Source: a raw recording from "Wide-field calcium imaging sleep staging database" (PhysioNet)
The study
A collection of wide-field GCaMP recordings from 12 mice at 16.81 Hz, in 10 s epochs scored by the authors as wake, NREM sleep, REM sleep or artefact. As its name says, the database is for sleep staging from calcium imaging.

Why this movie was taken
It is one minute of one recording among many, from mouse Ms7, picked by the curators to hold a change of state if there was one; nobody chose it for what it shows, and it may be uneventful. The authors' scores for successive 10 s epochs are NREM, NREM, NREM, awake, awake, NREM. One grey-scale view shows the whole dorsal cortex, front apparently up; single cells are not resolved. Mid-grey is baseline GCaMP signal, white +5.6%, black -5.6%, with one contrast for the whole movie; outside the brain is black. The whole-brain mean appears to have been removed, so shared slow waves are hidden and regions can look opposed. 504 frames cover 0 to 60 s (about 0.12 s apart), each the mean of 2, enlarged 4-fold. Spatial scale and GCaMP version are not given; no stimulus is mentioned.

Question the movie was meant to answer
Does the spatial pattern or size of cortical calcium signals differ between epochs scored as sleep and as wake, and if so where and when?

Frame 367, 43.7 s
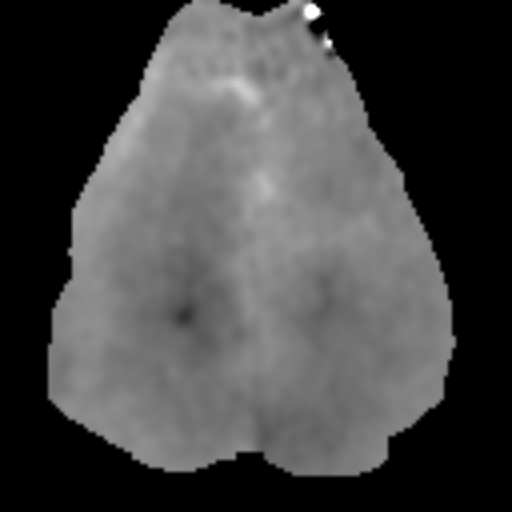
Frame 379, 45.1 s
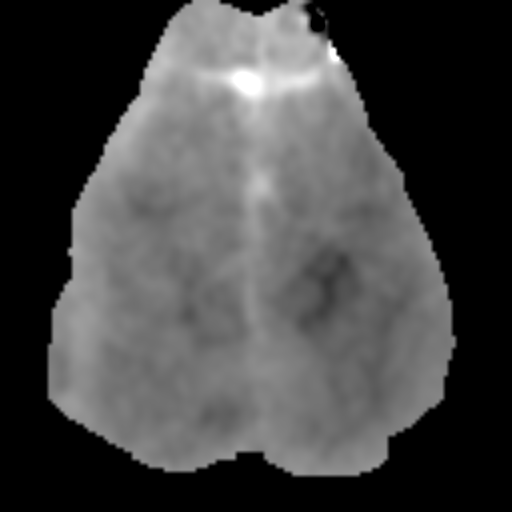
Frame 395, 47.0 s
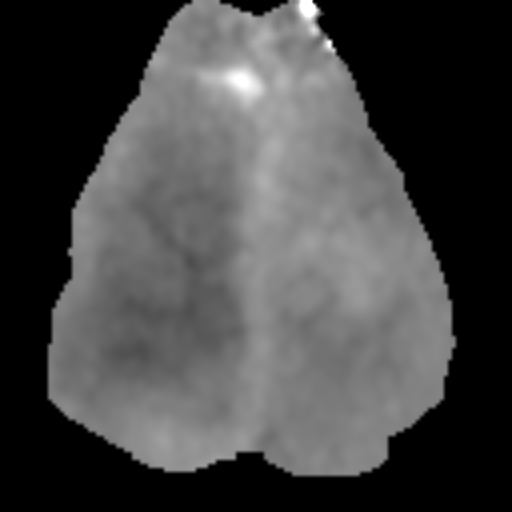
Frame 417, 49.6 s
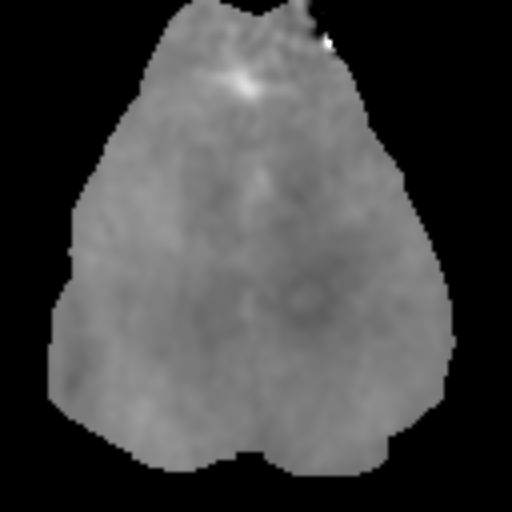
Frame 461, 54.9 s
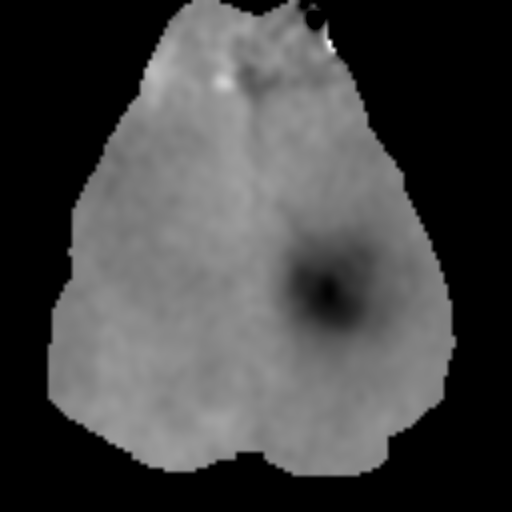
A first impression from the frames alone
Focal sub-second drops recur at one fixed cortical site across scored wake and NREM. Seen: the site drops 2 to 4% at 41.5, 46.0, 50.5, 54.9 and 58.1 s, after a single earlier drop at 8.0 s. The centre stays in almost the same place (compare 46.2, 54.9 and 58.1 s), and no equally sharp mirror event appears. Spacing is about 4.4 to 4.5 s for the first four late drops, then 3.2 s. Inference: this could be a recurring local off-period, or brief suppression in an excitable or injured patch. The background predicts nothing this focal or stereotyped, and the drops ignore the scored state boundary at 50 s. Caution: only about 252 frames appear distinct, so a fall of an eighth of a second is below the reliable time resolution.

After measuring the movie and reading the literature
One cortical spot blinks dark six times
In one minute of brain imaging from one mouse, a patch in the right hemisphere, probably hindlimb touch cortex, goes dark six times for about a quarter of a second with nearly the same shape each time, and these data cannot tell whether the cells fall silent, fire together and are shown with the wrong sign, or are misrendered by processing.

A patch in the right hemisphere, where hindlimb touch cortex should lie (inferred, no atlas), goes dark six times in this one minute, at 7.98, 41.43, 45.95, 50.36, 54.76 and 57.98 s. In the searched field these are the six largest focal dips, 15 to 23 robust SD. Each lasts two to three frames, covers about a fifth of the brain width and leaves the mirror site nearly flat. The observation is confirmed. No frame repeats its predecessor, though each is the mean of two.

The cause is untested, because sign cannot be checked without raw fluorescence, reflectance or LFP. What is seen is anatomy: six of six drops share one multi-lobed footprint (split-half r 0.91; leave-one-out 0.79-1.10). A slower swing at the same place follows vessels and shares no fine structure with the fast event (r 0.00), so the fast event is unlikely to be blood.

Silencing and a sign-reversed discharge both remain. I first favoured discharge because the fall is abrupt and recovery slow. A fairer fit, letting activity return gradually, describes an off-period equally well, so time course does not decide. The displayed sign and bright-going quick events at the same site in Ms7_fc1 favour silencing; no sign reversal was shown, and the published ratio correction of an earlier study keeps calcium rises bright. Negative background skew here hints weakly the other way.

Three results weigh against a strong reading. Vessel brightening follows 5 of 6 events (p 0.028), but vessels were similarly bright before the last four, as in an ongoing swing. The low mirror correlation is confined to parts of the minute and occurs without events too. And Ms10_fc3 shows abrupt dark transients of 3-5% near its lateral edges, so an artefact of correction or optics stays at about a quarter. Frame averaging, enlargement and mean removal could not make a fixed focal dip with a flat mirror; the ratio correction could have made or reversed it, and that cannot be tested here.

At this site, 0 of 5 other movies show such drops; the claim is for one movie of one mouse. Near-regular spacing rests on four intervals chosen afterwards, p 0.003 to 0.024. Events fall in scored wake and NREM.

Nearest known are interictal-like events in GCaMP mice (PMC5604087), which are bright and mostly bilateral. What is left as new is a dark, one-sided, spontaneous version. The record does not mention it; the source paper was not found. Deciding test: the same six times in raw fluorescence and green reflectance, and in EEG if recorded.

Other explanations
1) Local off-period or suppression, about 35%: see above; not excluded by time course. 2) Synchronous discharge with sign reversed, about 30%: no sign reversal was shown, and the group's earlier published ratio correction keeps calcium rises bright. 3) Processing or optical artefact (ratio correction, reflectance change, LED frame order), about 25%. For: one movie, no raw channels, and dark abrupt transients also at the edges in Ms10_fc3, so such transients are not special to this patch. Against: 6 of 6 same footprint, 2-3 frames, away from the edge, vessel-sparing. 4) Blood volume or vasomotion alone, about 3%: too fast, fine structure r = 0.00 with the vascular map; it does explain the slow swings. 5) Movement, hair or shadow, about 5%: fixed to a few pixels, split-half r = 0.91. 6) Mean subtraction, about 1%: mirror stays near flat.

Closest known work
Nearest: PMC5604087 (opened, passages), spontaneous interictal-like events in GCaMP6 mice. Same: brief, stereotyped, 0.1-0.5 Hz, includes somatosensory cortex. Differs: bright, over 10% dF/F, nearly always bilateral; 0 of 2 GP4.3 (Thy1-GCaMP6s) mice. PMC5550430 (opened, passages): picrotoxin interictal events in awake V1. Same: brief, local, fixed-map. Differs: drug, bright, secondary homotopic peak. PMC5223162 (opened, passages): bicuculline focal spikes, median interval 2.6 s, one hemisphere. Differs: drug, anaesthesia, mostly LFP. PMC8343016 (opened, passages): ictal calcium and blood rise at a 4-AP focus in awake mice; differs: seizures. PMC4686423 and PMC12632314 (abstracts only): optogenetically induced local slow waves or ON/OFF periods; same: local silencing; differs: induced, not spontaneous, not one wide-field patch. What is left as new: a dark, one-sided, spontaneous recurring event in a fixed patch, in 1 of 6 movies; no dedicated search for negative GCaMP transients was completed.

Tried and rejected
Repeated frames: none. Single-frame glitch: no, 2-3 frames. Blood as the fast source: no. Withdrawn after rechecking: kinetic evidence for a discharge; the need for a -13% to -47% floor in off-period fits; and decoupling from the mirror site as special to this movie. Mirror correlation in this movie is 0.04-0.08 overall against 0.69-0.90 in the other five, but by 10 s epoch it is -0.5, 0.1, 0.7, 0.8, -0.2, -0.1, so it is normal in 20-40 s; it is also low in one event-free epoch, other regions fall too in 40-60 s, and Ms7_fc6 has an epoch at 0.0. Circularity: the vessel map of a check used three of the events; repeated with an independent component in a check. Polarity from skewness and from vessel coupling (Ms7_fc1 in favour of vessels brightening after activity, fc6 not): inconclusive. A check stopped before its polarity part, redone in a check. Searches 34 and 36 were refused, limit reached.

